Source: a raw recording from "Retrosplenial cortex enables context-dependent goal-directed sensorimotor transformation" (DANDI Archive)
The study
Thirsty head-fixed mice learn to lick for water within 1 s of a 3 ms deflection of one whisker, but only during one of two background noises, which alternate every 20 trials. Licking after a 10 ms tone is always rewarded. The authors ask how context changes cortical activity flow from sensation to movement.

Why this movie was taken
It is one of many task recordings, not chosen for what it shows. Awake mouse RD041, left dorsal cortex through cleared skull, widefield; single cells are not resolved. GCaMP6f in layer 2/3 excitatory neurons (line inferred): brighter means more population calcium, but blood volume also alters brightness. One dF/F panel, each pixel's 25th percentile subtracted, -1.3% (black) to +3.0% (white); no haemodynamic, motion or bleaching correction applied for this clip. Anterior right, lateral up, midline bottom; top right corner is outside the brain. Approximate positions (x from left, y from top, %): whisker S1 (36,42), whisker S2 (34,26), tongue/jaw S1 (61,41), tongue/jaw M1 (74,52), anterolateral motor (80,66), whisker M1/M2 (70,81), retrosplenial (43,90). 0-29.85 s, 0.15 s per frame (15 raw frames averaged); pixels 27.8 µm, enlarged 2x. Brown noise (whisker rewarded): whisker deflections 2.9 and 25.7 s, first licks ~3.4 and ~26.2 s, water; no-stimulus trial 15.1 s, no lick response. Other movements are unlisted.

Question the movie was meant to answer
Does cortical fluorescence change around whisker deflections, licking and the no-stimulus trial, where and when, and does it change at other times?

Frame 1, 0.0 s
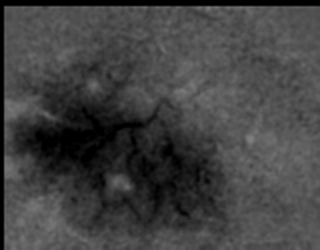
The dorsal cortex of this awake mouse is quiet before the first whisker deflection, with no area broadly active. What the camera collects is summed GCaMP6f fluorescence from layer 2/3 excitatory neurons, which brightens as calcium enters firing cells, dimmed by blood that absorbs light. From other work, a whisker deflection reaches whisker S1 through brainstem and thalamus, then spreads to S2 and whisker motor cortex; tongue/jaw and anterolateral motor areas are engaged as the mouse prepares and executes licking. Brown noise makes the whisker the rewarded cue here, so the recording can ask whether sensory activity is followed by frontal and orofacial activity, and what happens without a stimulus.

Frontal and lateral cortex sit near their low baseline, an even mid-grey. Parietal and medial somatosensory cortex, behind and medial to whisker S1, lies well below its own 25th percentile. The darkest part follows branching surface vessels, so raised blood volume probably contributes, perhaps a delayed dilation after earlier activity or movement; reduced neuronal calcium could add to it, and one channel cannot separate them. Small brighter islands, one in medial parietal cortex, others near S2 and tongue/jaw M1, may be local activity, but a single frame cannot show that.

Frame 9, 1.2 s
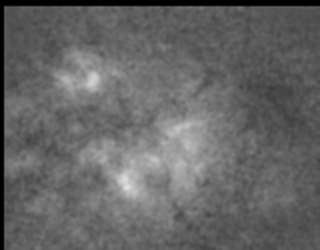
Medial somatosensory and parietal cortex switch on abruptly, 1.7 s before the first whisker deflection, so this activity is not evoked by the whisker stimulus. The brightest patch sits on the medial parietal island, which persisted throughout, while a broader band reaches forward toward territory that is probably limb somatosensory cortex. A separate focus lights up posterior to S2. All three strengthen within one 0.15 s frame, in compact patches that do not follow vessels, which suggests synchronous layer 2/3 firing. Whisker S1 joins in less than half as strongly (a rise of about 0.5% against 1.1-1.2% medially), and anterolateral motor cortex does not rise. A limb or body movement could drive this pattern, as could spontaneous cortical activity; unlisted movements leave both open.

Before that, the vessel-patterned darkening faded steadily over about a second. That course and vascular outline fit blood volume falling back, although returning neuronal calcium may contribute. Orofacial cortex was mildly active meanwhile: a patch between whisker and tongue/jaw S1 appeared by 0.3 s and lasted to about 0.9 s, so the cortex was not silent.

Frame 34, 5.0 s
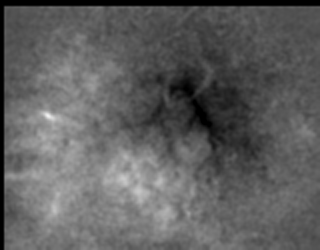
Medial somatosensory cortex, probably its forelimb territory, fires its strongest burst so far between the whisker deflection and the first lick, and blood then probably floods neighbouring tongue/jaw cortex. By 3.0 s a diffuse rise of 0.6-0.9% spans whisker S1, S2 and medial cortex, with patches near S2 and behind whisker S1. A compact oval medial to tongue/jaw S1 ignites at 3.15 s, saturates the display at 3.3 s and fades by about 3.8 s. Its onset precedes the first lick (~3.4 s), so it cannot start as lick feedback; body movement or lick preparation set off by the deflection could drive it. Tongue/jaw S1 peaks at 3.45 s, and tongue/jaw M1 and whisker motor cortex rise about 0.8%, anterolateral motor cortex about half that. Posterior streaks from 3.15 s and, later, doubled vessel edges show the tissue moving. A calcium-insensitive GFP mouse in this task also brightens broadly and along vessels around licking, so the compact, non-vascular oval is the safest neuronal signal.

A second limb focus, farther back, peaks near 4.35 s. Tongue/jaw S1 meanwhile darkens, and by 5.0 s the darkening runs along branching vessels toward tongue/jaw M1, about 1.6 s after the first lick. The GFP mouse darkens similarly from about 1.7 s after its lick, which supports dilation. Earlier, the 1.2 s burst spread into posterior cortex by 1.5 s and faded by about 2.0 s, leaving a posterior trough at 2.1-2.7 s.

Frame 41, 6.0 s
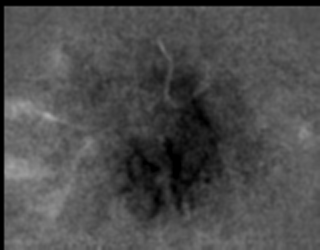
Medial somatosensory cortex, probably its limb territory, passes from activation into what looks like delayed blood filling. Small foci there still brighten at 5.1-5.3 s, so the population is not simply decaying from its second peak at 4.35 s. The patch then dims at 5.4 s, and branching dark lines emerge within it by 5.7 s and deepen through 6.0 s, joining the earlier tongue/jaw darkening. Darkening about 1.5 s after that local peak, along vessels, supports the dilation reading: active neurons probably recruit local blood flow, which absorbs the fluorescence. Falling calcium may contribute, and the true end of firing is hidden.

A separate focus posterior to S2 and lateral to whisker S1, close to the mapped auditory cortex and perhaps in auditory or neighbouring association cortex, flares within one frame at 5.1 s and fades over about 0.7 s. That time course, with the tissue now still, fits a brief synchronous neuronal burst. No listed stimulus coincides; an unlisted sound or movement, or spontaneous activity, could explain it. Anterolateral motor cortex still shows no broad rise.

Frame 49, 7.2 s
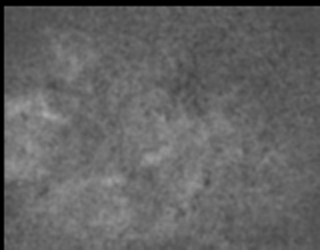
Blood is probably draining back out of orofacial and medial somatosensory cortex. The darkening peaks at about 6.15 s, then clears in sequence: tongue/jaw S1 recovers mostly by 6.6 s, while the medial, probably limb, patch shrinks last and is gone by 7.2 s. Tongue/jaw cortex also darkened first, so each area appears to run its own fill-and-clear cycle, as expected if vessels follow local activity. Renewed neuronal calcium may help lift the signal, but the speed does not show it: in a calcium-insensitive GFP mouse in the same task, tongue/jaw darkening after licking also clears by about 1% in 0.3 s.

A smaller dip near S2 lingers until about 6.9 s, perhaps the vascular sequel to the nearby 5.1 s flare. Small patches brighten for about a frame, between tongue/jaw S1 and M1 at 6.8 s and within medial somatosensory cortex at 7.2 s, while medial parietal cortex brightens diffusely from 7.0 s. No listed event coincides, so these are probably spontaneous or movement-related. Anterolateral motor cortex stays near baseline.

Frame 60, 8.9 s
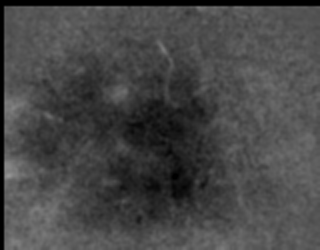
Medial somatosensory cortex fires again, more than 4 s after the only whisker deflection so far, so this is not a direct sensory response. The burst is as intense as anything yet in the posterior limb territory, though weaker than the saturating anterior burst at 3.3 s. It begins at 7.35 s between whisker S1 and the limb area, is strongest at the anterior-medial end by 7.5 s, spans the area at 7.8 s, and concentrates farther back by 8.1-8.25 s. That shift could reflect successive limb or trunk input. Posterior motion streaks at 7.35-7.5 s suggest that the mouse moved, although spontaneous spread remains possible. The focus posterior to S2 rises later, peaking near 7.95 s, while tissue near tongue/jaw S1 brightens only modestly.

Darkening follows first where activity faded first, at the anterior end, visible by 8.55 s, and covers medial somatosensory and much of whisker S1 by 8.9 s. This order and roughly 1 s lag fit delayed dilation, with falling calcium probably steepening the drop. A small spot in lateral whisker S1 remains bright, perhaps local firing or less blood. Anterolateral motor cortex rises little.

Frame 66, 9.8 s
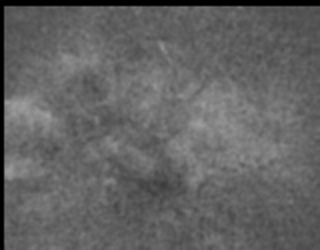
Medial somatosensory cortex comes out of its trough quickly, and part of it becomes active again during the recovery. Darkening is deepest at 9.0 s. It then clears around tongue/jaw S1 by 9.3 s and from most of whisker S1 by 9.8 s, leaving only a faint remnant medially. Much of this lifts in 0.3-0.6 s. Returning layer 2/3 firing could produce that, but blood volume alone can too: a calcium-insensitive GFP mouse in the same task shows recoveries just as fast. The dip therefore remains a mixture that this single channel cannot divide.

A narrow band medial to whisker S1, in probable trunk or parietal territory, emerges by 9.2 s, peaks at about 9.3 s and fades by 9.6 s, consistent with a short population burst inside the still-dark tissue. Tongue/jaw S1 and M1 then brighten broadly but modestly by 9.8 s. With no listed stimulus, unlisted movement or spontaneous activity is possible; anterolateral motor cortex shows little rise.

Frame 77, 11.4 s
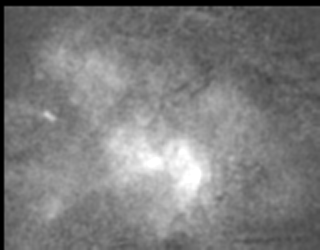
Medial somatosensory cortex, probably its limb territory, fires in two bursts with no whisker deflection to drive them. The weaker burst at 10.05 s has two foci and fades by about 10.5 s; no clear dark trough follows. Cortex between whisker and tongue/jaw S1 brightens just after it, at 10.2 s. Similar paired foci then ignite far more strongly, rising from 11.25 s and near the top of the range by 11.4 s, as if overlapping, probably fore- and hindlimb, populations were recruited again. Vessel edges shift at this moment, so the mouse probably moved, although the signal is too compact and area-specific to be motion alone.

The lateral focus behind S2 led, starting at 10.65 s, flaring by 10.8 s and extending toward S2 by 11.4 s. Cortex medial to it, perhaps visual association, dimmed at 10.95-11.1 s and recovered within about 0.3 s; reduced firing or a brief blood-volume change would both fit. Anterolateral motor cortex shows no comparable rise.

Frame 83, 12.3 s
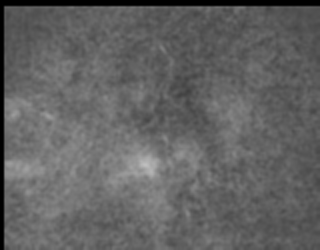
Medial somatosensory cortex reaches the peak of this burst at 11.6 s, when the two probable limb populations fuse into one active band, then shuts down in stages. The posterior population weakens first, by 11.7-11.8 s, while the anterior one stays strong until 12.0 s and then collapses; only a weak posterior spot outlasts it at 12.3 s. Such staggered endings could reflect different limbs moving or being touched at different times. Streaks and doubled vessel edges are strongest at 11.6-11.7 s and fade with the burst, strengthening the link to body movement.

Other areas join in: the focus behind S2 stays active as two subfoci until 12.0 s, tongue/jaw S1 brightens modestly, and a faint medial frontal patch, perhaps secondary motor cortex, appears at 11.6-11.8 s. Anterolateral motor cortex shows no clear focal rise.

By 12.3 s, cortex between whisker and tongue/jaw S1 darkens, perhaps early dilation, reduced firing, or both.

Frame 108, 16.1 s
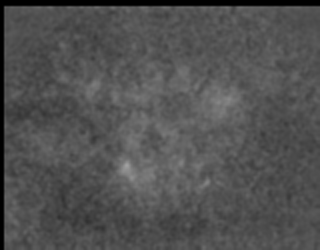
The no-stimulus trial at 15.1 s brings no rise in whisker S1 or anterolateral motor cortex, matching the absent lick response; whisker S1 in fact falls by about 0.7% between 15.0 and 15.6 s. The lateral focus behind S2 is bright at 15.3-15.5 s, with a weaker posterior band, but it also flared at 12.9-13.8 and 14.4 s, as it did earlier without a listed event, so its timing here may be coincidental. Medial, probably limb, somatosensory cortex brightens weakly at 15.75-15.9 s, to about 1%, far below the limb bursts that come with tissue movement. By 16.1 s only faint spots remain in tongue/jaw S1 and medial cortex.

Beforehand, medial somatosensory cortex fell into a vessel-patterned trough by 12.9 s, about 1.3 s after its burst peaked. The lateral part cleared by 13.5 s, while a medial remnant stayed dimmer than its surroundings to about 14.1 s. This slow tail favours dilation, although reduced firing may contribute. Cortex between whisker and tongue/jaw S1 then brightened by 14.1 s along with orofacial areas, and a compact focus between S2 and whisker S1 appeared at 14.7-15.0 s. With no deflection, this is probably spontaneous or movement-related, and it shows that a focal patch in whisker cortex need not be whisker-evoked.

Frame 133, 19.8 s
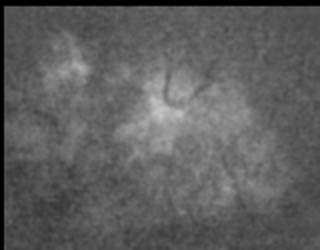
Orofacial cortex becomes active twice with no whisker deflection, the second time with frontal motor areas. A small focus at the anterior edge of whisker S1 appears at 16.5 s, activity spreads across tongue/jaw S1 by 17.2 s and subsides by about 18.3 s. By 19.65-19.8 s a neighbouring focus, between whisker and tongue/jaw S1, is brightest, and activity reaches tongue/jaw M1 and, by about 0.3-0.4%, the anterolateral and whisker motor areas. This is the first frontal rise without signs of tissue movement, though whisker motor cortex was brighter during the earlier movement-associated bursts. No lick is listed, so face or whisker movement, or spontaneous activity, could explain it; the medial limb territory is not leading this time. Dark vessels crossing the active zone probably lag the surrounding calcium rise, or are already dilating.

Posterior cortex, probably visual at its far end, follows a different course. It darkens from 16.2 s, brightens by 17.2 s, and its activity shifts anteromedially toward parietal cortex by 19.2 s before fading, perhaps as a spontaneous travelling wave. The focus behind S2 returns from 18.45 s and is still active at 19.8 s.

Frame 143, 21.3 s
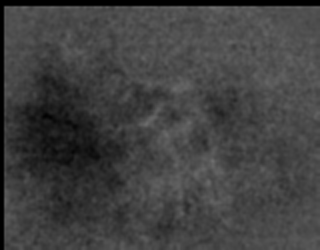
The orofacial-frontal activation winds down from its edges and gives way to a deep posterior trough. Anterolateral and whisker motor cortex lose their weak activity by about 20.3-20.6 s, while tongue/jaw S1 and adjoining medial somatosensory cortex hold on longer, as if the population burst retreats to its sensory core. The focus behind S2 stays active until 20.3 s and is gone by 20.6 s.

A small dark spot at the anterior edge of whisker S1, next to the 19.8 s focus, appears by 20.3 s. Posterior cortex then drops by about 0.8% within one frame at 20.7 s, partly rebounds, and darkens again with whisker S1 by 21.0 s. By 21.3 s whisker S1 has partly recovered, but the region behind it, probably visual association cortex, is darkest, with a vessel standing out. That region had been active at 0.8-1.0% until about 19.5 s, so dilation after local activity is possible, though the stepwise onset could equally mean a drop in layer 2/3 firing. Patchy darkening around tongue/jaw S1 fits delayed dilation.

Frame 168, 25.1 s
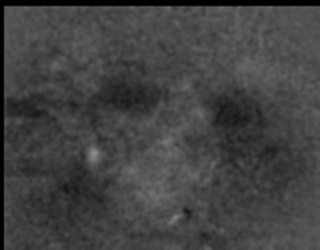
Activity alternates between orofacial and medial somatosensory cortex in the seconds before the second whisker deflection, due at 25.7 s. The posterior trough is largely gone within 0.6 s, by 21.9 s, as a ring of tissue around whisker S1 brightens at 21.6-21.75 s, brightest beside S2. Orofacial and medial somatosensory cortex follow at 22.0-22.4 s, then medial posterior cortex, near retrosplenial, at 22.65-22.95 s, while the focus behind S2 dips below baseline. Tongue/jaw M1 peaks at 23.55 s and tongue/jaw S1 by 23.85 s, along with the focus behind S2 and a patch posterior to whisker S1. By 24.4 s the anterior orofacial territory has fallen below baseline and medial, probably limb, cortex is strongest; it fades by 25.1 s. The reversal could be firing that stopped, dilation, or both; a calcium-insensitive GFP mouse in this task changes as fast. No lick is listed, so other movement or spontaneous activity may drive it.

At 25.1 s the anterior part of whisker S1 is darkened without strong preceding local activity, and a compact focus, probably in parietal or visual association cortex, is bright. The coming whisker response will therefore start from an uneven baseline.

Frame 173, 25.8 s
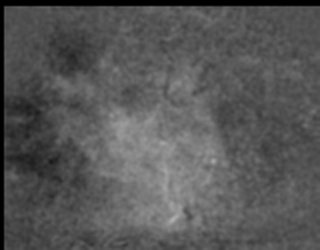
Somatosensory and medial cortex light up broadly around the second whisker deflection (25.7 s), before the first lick at about 26.2 s, so licking itself cannot explain this onset. The rise begins in the 25.65 s frame, which should span the deflection, as a patch at the medial edge of whisker S1, with weaker patches behind S2 and near tongue/jaw S1. By 25.8 s limb cortex has gained about 0.9-1.2% and whisker S1 and S2 nearly as much, about 0.8%; whisker S1 looks dimmer only because it climbs from its earlier trough. Tongue/jaw M1 and anterolateral motor cortex gain about 0.5% and whisker motor cortex about 0.7%, with no distinct frontal focus. The 2.9 s deflection was followed by a similar broad 0.6-0.9% rise, whereas the no-stimulus trial was not. That repeat supports a component locked to the deflection, but frames of 0.15 s cannot resolve a volley from whisker S1 to motor cortex, and movement or arousal may contribute.

Far-posterior cortex and a spot posterior and lateral to S2 remain dark. The compact posterior focus was gone by 25.4 s, as that region dimmed, so it was a brief separate event.

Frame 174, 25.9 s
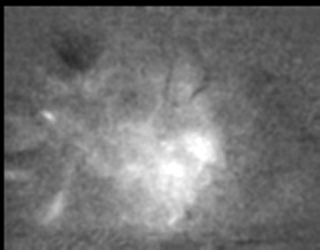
Medial somatosensory cortex, probably its fore- and hindlimb territories, ignites within one frame, roughly 0.3 s after the whisker deflection and just before the first lick. Two foci reach the top of the signal range, with a weaker third behind them, inside a broad glow extending toward the midline. The anterior focus lies close to the one that saturated at 3.3-3.45 s, at the same delay after the first deflection, and the pair roughly resembles the 11.4 s burst, which came without a stimulus. New posterior streaks suggest the tissue shifted, so the mouse probably moved its limbs or body, perhaps startled by the deflection or preparing to lick. In another mouse in this dataset, a similar limb focus accompanies a tone-triggered lick as well as a whisker-triggered one, which favours movement over whisker input.

The lead has moved from the medial edge of whisker S1 to limb cortex, so an early deflection-locked response may have been overtaken by movement-related activity. Tongue/jaw S1 has gained about 1.3% and whisker S1 about 1.2% since before the deflection; tongue/jaw M1 gains about 1% and anterolateral motor cortex about 0.7%, diffusely. The spot posterior and lateral to S2 stays dark, while far-posterior darkening partly lifts, possibly through tissue displacement.

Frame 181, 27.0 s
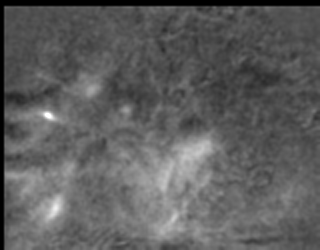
Medial somatosensory cortex reaches the movie's most extensive activation at 26.1 s, just before the first lick (about 26.2 s), so most of this recruitment precedes licking and cannot be feedback from it. The probable limb populations merge and saturate the display, hiding their true peak. Activity extends into tongue/jaw S1, which peaks near 26.25 s, about 2% above its level before the deflection, and persists at 26.4 s, consistent with lick preparation plus tongue and jaw sensation, while central whisker S1 is already fading.

The broad burst collapses by 26.7 s, leaving a strong oblique limb-area band that fades by about 27.2 s. Tongue/jaw S1 and its medial border then darken, probably through falling calcium and early dilation. Persistent posterior streaks and newly doubled anterior vessel edges suggest continued body movement, and a calcium-insensitive GFP mouse also brightens diffusely around licking, so the diffuse glow is less surely neuronal than the compact limb focus.

A faint medial frontal patch, perhaps secondary motor cortex, appears by 26.3 s. Anterolateral motor cortex rises about 1% from its low pre-deflection level as part of the hemisphere-wide change, with no focus of its own. A patch at the posterior border of whisker S1 and S2, nearer the whisker areas than the earlier lateral flares, is present from 26.3 s, and a tiny whisker S1 spot at 27.0 s is too late for a direct whisker response.

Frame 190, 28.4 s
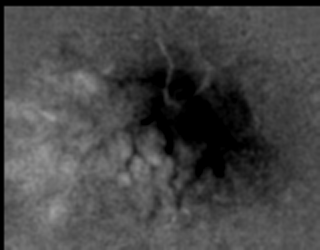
Tongue/jaw cortex enters the deepest trough of the movie while the mouse is probably still licking or swallowing, although no later licks are listed. The darkening grows from a spot at the medial edge of tongue/jaw S1 at 27.3 s, runs along branching vessels by 27.6 s, and by 28.4 s fills tongue/jaw S1, adjoining limb cortex and part of tongue/jaw M1, hitting the display floor. It builds over about a second, and the same territory darkened after the first lick near 3.4 s. A GFP mouse in the same task, whose signal cannot report calcium, darkens over tongue/jaw and frontal cortex at a similar delay, which strongly supports dilation following orofacial activity; falling calcium may contribute. Two lateral vessels stand out brighter than the darkened tissue, perhaps veins whose volume changes less than that of the arterioles and capillaries around them.

Posterior-medial somatosensory and parietal cortex stays active meanwhile, with a compact focus at 27.9 s, then weakens as dark branches thread through it. The patch at the posterior border of whisker S1 and S2 also peaks around 27.9 s. Posterior streaks fade, return at 27.9 s and fade again, suggesting renewed body movement. Anterolateral motor cortex sinks with the trough, to about -0.8%.

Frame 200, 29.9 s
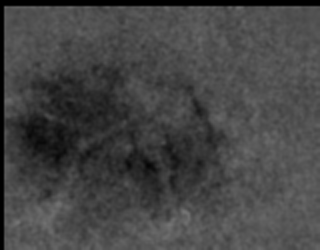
Posterior cortex brightens once more, then drops below baseline as the orofacial trough begins to lift. Activity behind whisker S1, probably in parietal and visual association cortex, strengthens until 28.8 s, while the patch at the posterior border of whisker S1 and S2 weakens. It collapses by 29.1 s and is well below baseline by 29.25 s, a fall of about 2% in 0.45 s, with whisker S1 also dim; the far-posterior part is still darkest at 29.9 s. Layer 2/3 firing may have stopped, with dilation prolonging the trough.

Tongue/jaw S1 stays near the display floor through about 29.25 s while darkening deepens and spreads medially, then recovers in steps, to about -0.8% at 29.55 s and -0.3% at 29.85 s, leaving mainly vessel-shaped remnants. A calcium-insensitive GFP mouse in this task recovers as fast or faster, so this pace fits blood draining and does not show firing returning. The lateral vessels lose their contrast as the tissue recovers, which fits lumens lacking GCaMP simply dimming less than the tissue. Anterolateral motor cortex only returns to baseline.

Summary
Layer 2/3 excitatory neurons of this awake mouse appear to fire in brief, area-wide bursts, followed by troughs in which delayed blood-vessel dilation and reduced firing cannot be fully separated. Fluorescence changes almost continuously, and much of it is unrelated to listed events. Medial, probably limb, somatosensory cortex bursts at 1.2, 3.15-3.45, 4.35, 7.35-8.25, 10.05, 11.4-12.0 and 25.95-26.7 s, often while tissue shifts suggest body movement; the largest, at 3.3 and 26.1 s, saturate the display. Lateral flares posterior to S2 recur, including 5.1, 7.95, 10.8, 13.65, 15.3 and 18.9 s. Tongue/jaw cortex is active around 3.45, 17.2-17.9, 19.8, 23.6-23.9 and 26.1-26.4 s; at 19.8 s a weak rise reaches the frontal motor areas without signs of tissue movement.

Troughs typically begin about 1-1.5 s after strong activity and often follow vessels. In two clips from a calcium-insensitive GFP mouse, tongue/jaw and frontal cortex darken along vessels from about 1.7 s after the first lick and can recover by about 1% in 0.3 s. The speed of a trough therefore does not tell firing from blood. The movie ends with posterior and medial cortex dark.

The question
Largely yes, though causes stay mixed. Both whisker trials run alike. A diffuse rise (0.6-0.9% at 3.0 s, about 0.5-1.2% at 25.8 s) spans whisker S1, S2 and medial cortex. A limb focus then ignites at 3.15 and 25.95 s, before the first lick, and tongue/jaw S1 peaks near the first lick (3.45 and 26.25 s). Tongue/jaw M1 and whisker motor cortex rise too, anterolateral motor cortex least, without a focus of its own. Vessel-patterned orofacial darkening follows (5.0 and 28.4 s). The no-stimulus trial shows no whisker S1 or anterolateral motor rise, only a lateral flare at 15.3 s and weak limb activity at 15.75 s. Strong changes at 1.2, 7.5, 11.4 and 19.8 s lack listed events. Movement, which in the GFP mouse alone gives broad brightening around licks, cannot be removed from the diffuse signal. A sensory-to-motor order is not resolved, and two whisker trials in one context cannot test context.

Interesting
1. Nearly the same anterior limb focus ignites about 0.3 s after both deflections, and a similar pair appears at 11.4 s without a stimulus. In a different mouse of this dataset, a limb focus accompanies a tone-triggered as well as a whisker-triggered lick. It may reflect body movement or lick preparation rather than whisker input. Fairly sure of the recurrence, less of the cause. Limb video, and movement-matched trials with and without deflections, would test it.

2. The lateral flares are not one fixed spot. Most sit posterior to S2 near auditory cortex (5.1, 10.8, 15.3 s), but others lie at the posterior border of whisker S1 and S2, roughly 0.4 mm away (26.4-28.8 s), or between S2 and whisker S1 (14.7-15.0 s). They may be auditory, association or whisker patches responding to noise, self-made sound or arousal. Recurrence is clear; identity is a guess. Tone mapping, sound recording and pupil tracking would help.

3. Troughs look partly vascular, since the GFP mouse reproduces their vessel pattern and speed after licking. Limb arterioles in awake mice begin to dilate about 0.6 s after locomotion starts [PMC7556878], and widefield GFP changes with movement [PMC12119086]. Whether pauses in firing add to them is open. Interleaved isosbestic or reflectance imaging and simultaneous electrical recordings could tell.

